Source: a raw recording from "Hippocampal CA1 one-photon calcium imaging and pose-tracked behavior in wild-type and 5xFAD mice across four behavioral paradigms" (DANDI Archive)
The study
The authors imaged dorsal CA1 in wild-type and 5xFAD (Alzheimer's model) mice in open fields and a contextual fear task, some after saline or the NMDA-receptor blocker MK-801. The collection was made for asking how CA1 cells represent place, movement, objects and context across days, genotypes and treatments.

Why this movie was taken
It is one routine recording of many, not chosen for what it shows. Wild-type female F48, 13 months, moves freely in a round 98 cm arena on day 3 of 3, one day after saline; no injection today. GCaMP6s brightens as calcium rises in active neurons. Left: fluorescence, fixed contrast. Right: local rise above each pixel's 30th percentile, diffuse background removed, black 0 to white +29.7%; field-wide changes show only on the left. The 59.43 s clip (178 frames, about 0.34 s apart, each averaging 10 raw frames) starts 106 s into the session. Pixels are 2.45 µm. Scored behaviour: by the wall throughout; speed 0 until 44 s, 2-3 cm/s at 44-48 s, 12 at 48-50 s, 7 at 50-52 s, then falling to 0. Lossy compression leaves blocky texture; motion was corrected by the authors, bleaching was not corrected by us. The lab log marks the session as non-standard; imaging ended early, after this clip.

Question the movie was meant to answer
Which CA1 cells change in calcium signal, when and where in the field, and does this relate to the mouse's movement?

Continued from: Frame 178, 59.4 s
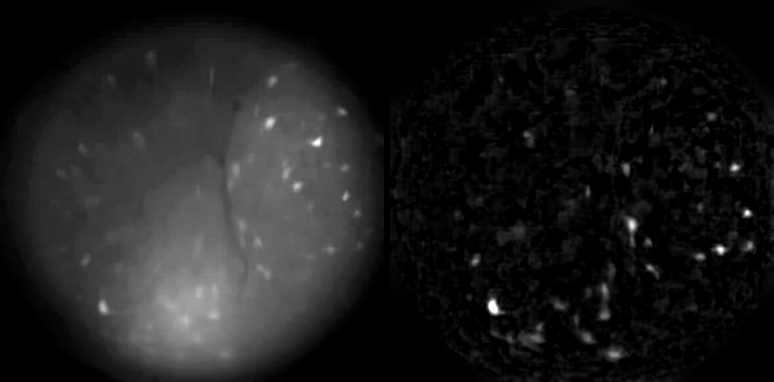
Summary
Dorsal CA1 neurons are active in sparse, changing sets of cells, and GCaMP6s reports their bursts as calcium rises lasting about a second or more. While the mouse sat by the wall (0-44 s), individual cells took turns. Groups rose together near 5.5 s (the largest before 43 s, about 25 cells), 12.4, 15.8, 23, 35.3 and 43.3 s, often with a small swell of the whole-field glow and separated by lulls. This suggests brief shared drive, possibly ripple- or arousal-related. Between 43.0 and 44.0 s, as walking was about to be scored, the glow jumped by a quarter to nearly a half across the field and the cells above 5% rose from about 11 to 40. A few cells then gave strong, longer responses from 44.3-45.7 s. Activity peaked at 48.0-49.7 s with the fastest movement (70-77 cells above 5%) and then declined with changing membership. During slowing and stopping, some cells burst repeatedly (53.7, 55.7 and 59 s in one; 53.1 and 56.4 s in another). By 59.4 s the glow was back at its resting level, but about 25 cells were still raised. Resting somata stayed sharp and in place through the run, so tissue or focus shift is unlikely to explain the main change, though a local shift on the dim side of the field is possible.

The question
The movie answers partly. It shows which cells change and when: the cluster beside the vessel and the far cells opposite contribute during rest (0.0, 43.6 s), the bright glow holds a strong resting responder (21.8 s), and many cells on both sides are raised during the run (50.0 s), most having declined by 59.4 s. Activity is denser and longer-lasting around movement and, in 2-s means, rises and falls broadly with speed. It does not require movement, however; the surge starts slightly before walking is scored, and single cells outlast it. The far pair, strong at 43.6 s, has faded by 50.0 s. In a day-1 clip of this mouse, movement of only 1-2 cm/s also came with a brighter glow and more active cells, whereas in a more active wild-type mouse locally active area did not follow speed. With one bout, always by the wall, speed, place and arousal cannot be separated.

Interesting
1. The second cell of the pair at the glow's outer edge builds from 44 s and stays raised to 59.4 s, outlasting the run, while its partner peaks at 44.7 s and has largely decayed by 51 s. This could be sustained bursting or a place response where the mouse stopped; slow calcium clearance is less likely, given the partner's decay. I am fairly confident it is cellular. Full-rate deconvolution and repeated visits to the same place would test this.

2. An elongated cell at the glow's rim is weakly raised at 21.8 s, strongly at rest from 27.5 s and strongly again during the run (45.7-50.0 s), at the same position each time. The same cell may serve resting activity and running. By contrast, the small cluster cell that burst repeatedly at rest fell silent during the run. Tracking both over more bouts, with simultaneous ripple recording, would test this.

3. The whole-field glow rises before most somata and before scored walking. It may be neuropil reporting arousal or movement preparation; in striatum, neuropil signals can likewise precede somata (PMC6338468). Blood-volume changes are not excluded. Pupil or head-motion recording and a calcium-independent reference label would test this.

4. Thin processes light beside active somata, sometimes fading first (12.8-14.1, 44.7-45.7 s). Dendrites may carry brief spike-driven calcium that clears faster than somatic calcium. Confidence is moderate at best, because oblique geometry and lens blur can mimic this. Two-photon imaging with a static red label would help.

